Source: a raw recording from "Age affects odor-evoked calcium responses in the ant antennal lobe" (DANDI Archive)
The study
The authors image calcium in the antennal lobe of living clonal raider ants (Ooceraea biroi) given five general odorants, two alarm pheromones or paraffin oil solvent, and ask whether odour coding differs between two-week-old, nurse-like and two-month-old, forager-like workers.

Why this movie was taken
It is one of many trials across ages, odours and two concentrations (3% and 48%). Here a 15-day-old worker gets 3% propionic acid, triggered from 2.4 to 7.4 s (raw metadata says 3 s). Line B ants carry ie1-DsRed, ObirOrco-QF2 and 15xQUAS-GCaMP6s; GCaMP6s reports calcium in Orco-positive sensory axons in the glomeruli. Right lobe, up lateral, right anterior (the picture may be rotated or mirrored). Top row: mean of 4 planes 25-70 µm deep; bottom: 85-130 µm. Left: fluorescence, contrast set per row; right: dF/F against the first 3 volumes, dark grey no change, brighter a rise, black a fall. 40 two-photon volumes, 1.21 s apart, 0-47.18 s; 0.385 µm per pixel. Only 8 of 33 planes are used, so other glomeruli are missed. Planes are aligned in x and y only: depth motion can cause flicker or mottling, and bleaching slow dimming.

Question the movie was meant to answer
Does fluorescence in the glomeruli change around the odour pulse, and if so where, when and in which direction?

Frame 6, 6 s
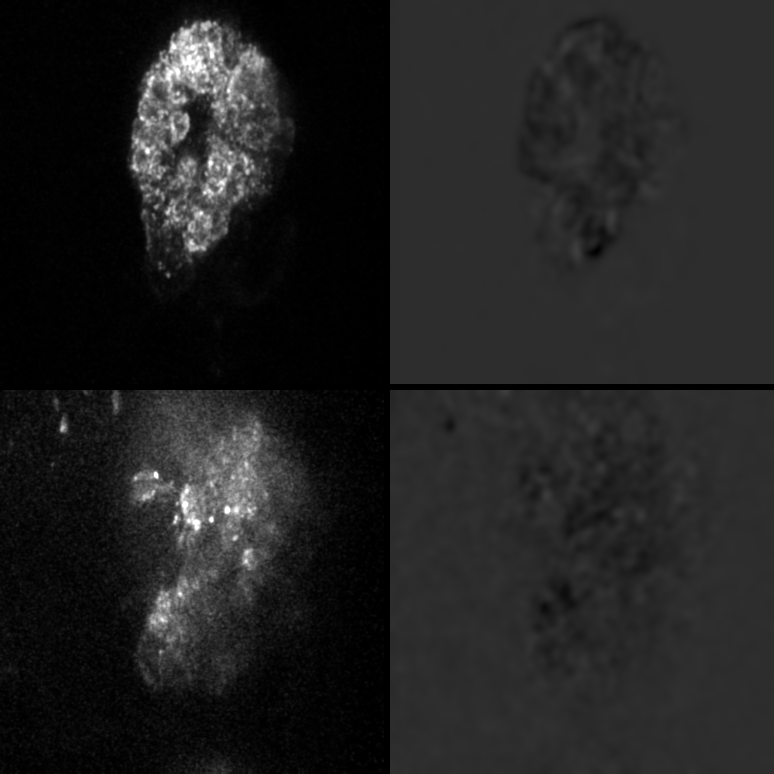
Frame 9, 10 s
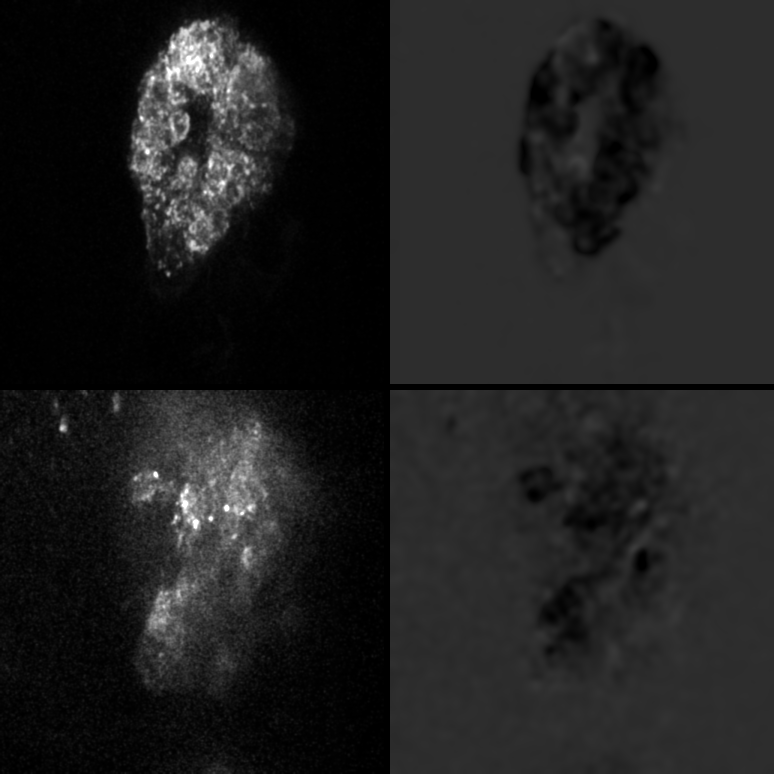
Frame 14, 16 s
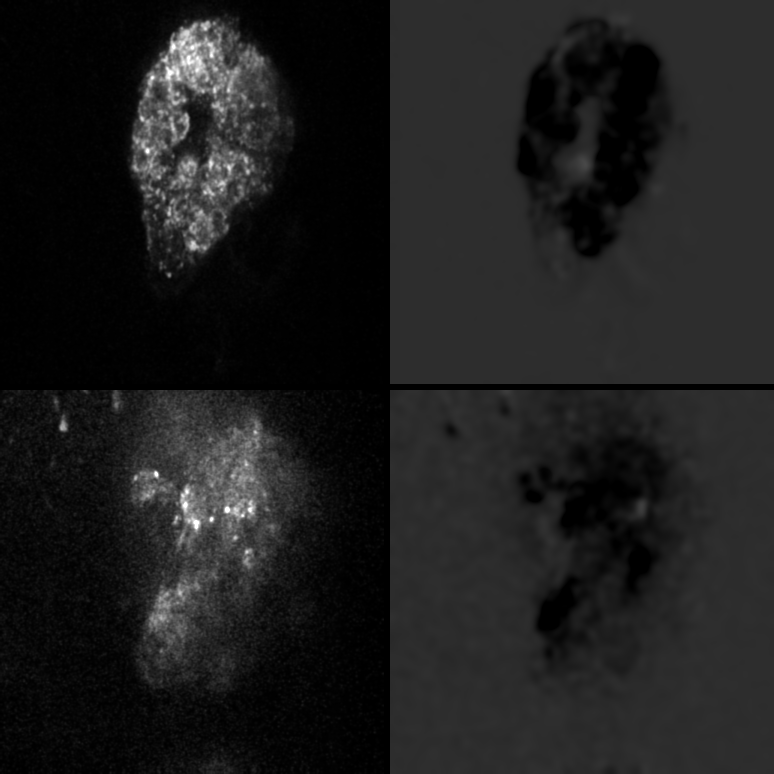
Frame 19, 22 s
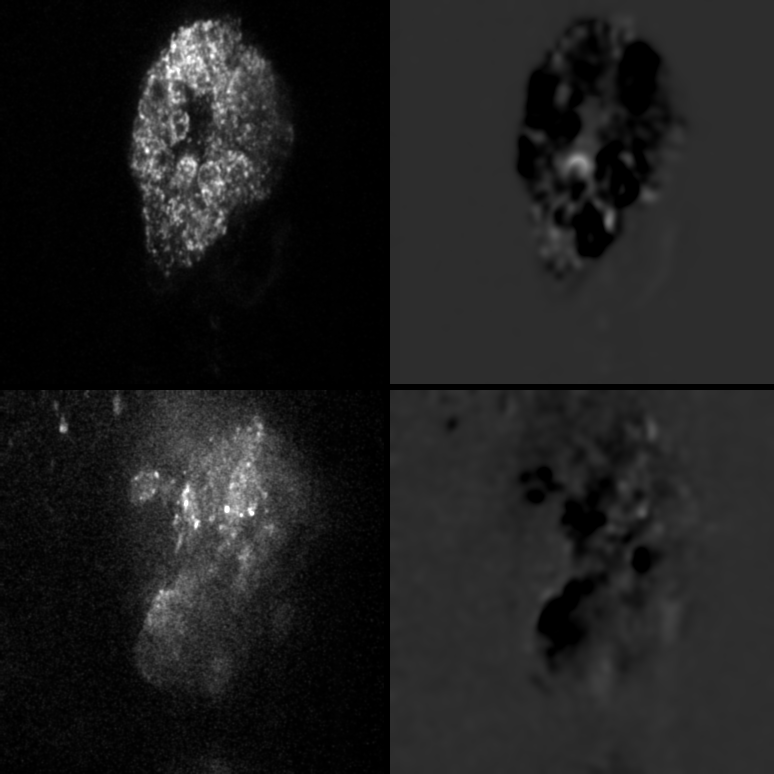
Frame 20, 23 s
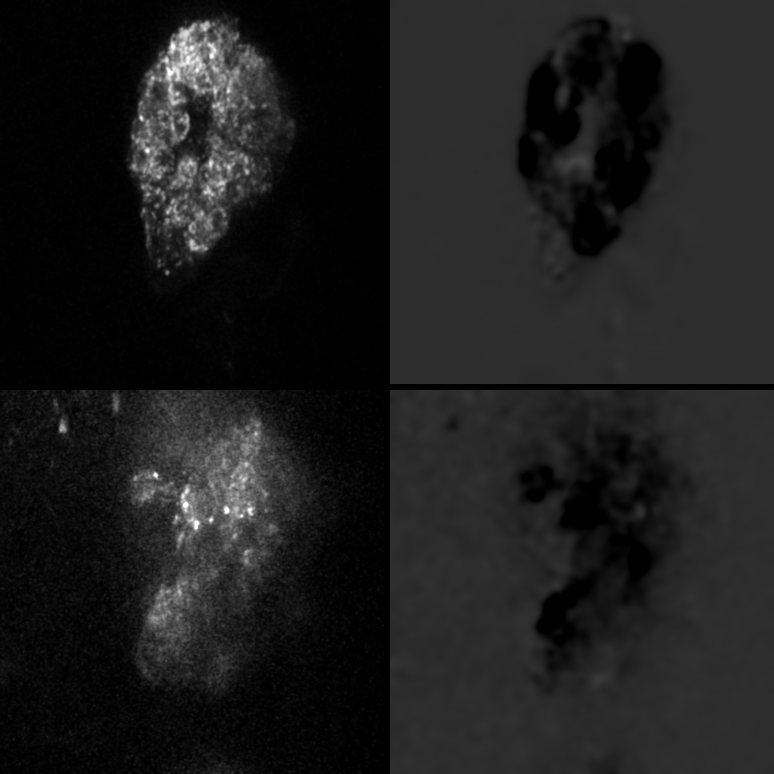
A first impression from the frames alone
Broad, slow loss of GCaMP6s signal begins during the propionic acid pulse, outlasts it by seconds, then levels off with no preceding rise. Seen: dF/F darkens from about 5 s at both depths, deepens until about 16 s, then holds to 21 s while glomerular outlines stay largely preserved. The earlier notes report a solvent trial in this ant falling about four times more slowly in the shallow planes and other 3% trials repeating the fall. Established: some odours inhibit insect receptor neurons, and GFP-based indicators are dimmed by acid. Inference: a lobe-wide tonic suppression, a lasting change in the axons' internal state or an acid effect could lower the signal. A fall across almost all sampled inputs is not the sparse activation expected from receptor coding. Bleaching and slow depth drift remain partial explanations.

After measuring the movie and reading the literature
Acid odour dims most smell inputs in ants
In 4 of 4 trials from what are probably two ants, a puff of dilute propionic acid was followed by a fall of roughly a tenth to a fifth in the calcium-dependent glow of most imaged smell-nerve endings, a step not seen in the single plain-solvent trial available.

The evidence needed most is missing: only one solvent trial is available, its place in the trial order is unknown, and depth cannot be registered from averaged planes. What follows is limited to four acid trials, probably two ants.

Sensory axons can carry resting activity, so an odour may speak by turning inputs down. In this young clonal raider ant, 3% propionic acid was followed by dimming of all 81 patches sampled, 75 by more than 10%. Mean shallow light is nearly flat for 3.6 s, falls from about 5 s, loses 22% by 16 s and then holds. Across all four acid trials 304 of 320 patches fell and 231 fell by more than 10%, compared with 8 of 77 in oil and 9 of 61 with alarm pheromone. Six acid patches rose by over 5%, so the fall is broad, not universal. The same measure found a local rise of 66% with alarm pheromone, so excitation was detectable.

Bleaching should be steepest at laser onset; in three of four acid trials the fall speeds up later and then flattens. The fourth, 5484, declines from the start and cannot exclude bleaching. Depth drift fits poorly: a fifth of the light is lost while the image still matches baseline at about 0.95, both depths dim together, and warping does not restore it. Yet the alarm trial shares part of the shallow spatial pattern (r 0.31-0.57), and the oil trial drifts to the same level by 47 s. It is therefore the early step, not the final level or the map, that separates acid from oil. One acid trial, 9081, largely recovers.

I favour real suppression of resting calcium in many Orco-positive terminals, at about 65%. Calcium itself is inferred, because GCaMP also responds to pH. The mechanism is untested: unlabelled acid-sensing neurons might recruit inhibition, or the odour might silence active receptors. Flies supply precedents: slow, global chloride entry in Orco axons, and odours that lower basal firing and terminal GCaMP.

The source paper already notes a very small negative deflection to propionic acid in two focal glomeruli, and calcium decreases are known in ant projection neurons. What remains new is the breadth, size and duration at 3%. The passages read do not report these, and the paper's count of responding regions admits only rises. This is a new, broad case of a known kind. Comparing every oil, acid and non-acid trial in the archive, in trial order and with all 33 planes, is the next check.

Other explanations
1) pH or acid effect on indicator or neurons, about 12%. For: an acid; broad, slow, lasting. Against: vapour reaches the antennae while the brain is perfused with buffered saline (Methods); 9081 partly recovers. Untested. 2) Depth or tissue movement, about 10%. For: z not registered, shifts occur in several trials, and the alarm map shares part of the shallow pattern. Against: both depth groups dim together, correlation stays about 0.95, x-y warping changes nothing. 3) Trial order, laser or gain change, about 8%. For: one solvent trial, order unknown, baselines differ between trials (1298, 1658, 2093 in the same ant). Against: 4 of 4 acid trials step at a similar time. 4) Bleaching as main cause, under 5%: it should be fastest at laser onset, but in three trials the fall speeds up after 4-6 s and flattens. It fits 5484 no worse and may explain part of that trial and of the oil decline. 5) Air or valve artefact, under 5%: the oil and alarm trials use the same valve cycle without the step.

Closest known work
Nearest: PMC11265976 (opened), same dataset; very small propionic acid dips in two focal glomeruli. Left as new: the breadth (231 of 320 patches falling more than 10% in four trials), size and duration at 3%. PMC6957311 (opened): Drosophila Orco axons; odours cause moderate global plus strong odour-specific chloride influx, outlasting the recording; acetic acid raised antennal chloride without significant calcium response. Differs: fly, chloride, no lobe-wide calcium fall for acid in passages read. PMC5676773 (passages opened): inhibitory odours lower OSN basal firing and GCaMP6m in glomeruli; single receptor classes, no acid result found. PMC2841603 (passages opened): Camponotus antennal lobe, 12% of responses were slower calcium decreases; projection neurons, aldehydes, ketones and alcohols. PMC4994068 (passages opened): presynaptic GABA receptors and post-pulse hyperpolarisation in fly OSN axons; shorter. PMC13733831 (abstract only): spontaneous calcium activity in pupal clonal raider ant OSNs. PMC10334690 was not in the open collection.

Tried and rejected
Exponential (bleaching) and linear drift: rejected for three acid trials, not for 5484. Depth motion by correlation, sharpness, x-y warp and wide-mask light: not supported, but true z registration is impossible with 8 planes averaged in groups of four. Saturation: negligible. Punctum outside the lobe: uninformative, dims more in oil. Late oil drift as a template for the acid map: r -0.06 to 0.09. Claim that every region falls: rejected beyond the main movie; 16 of 320 acid patches do not fall and 6 rise over 5%, including +23% in a deep patch of 9081, which could be local excitation or motion. Projection and display: the fall was measured in the fluorescence panels, not the dF/F display; contrast is fixed within a movie, so neither can create it. Averaging four planes can hide single-plane excitation and blend opposite changes, and background planes dilute amplitude; uncorrected z motion could still contribute. The clip is the entire 40-volume recording, so excerpting is not a cause. Searches on acid quenching were refused when the allowance ran out.

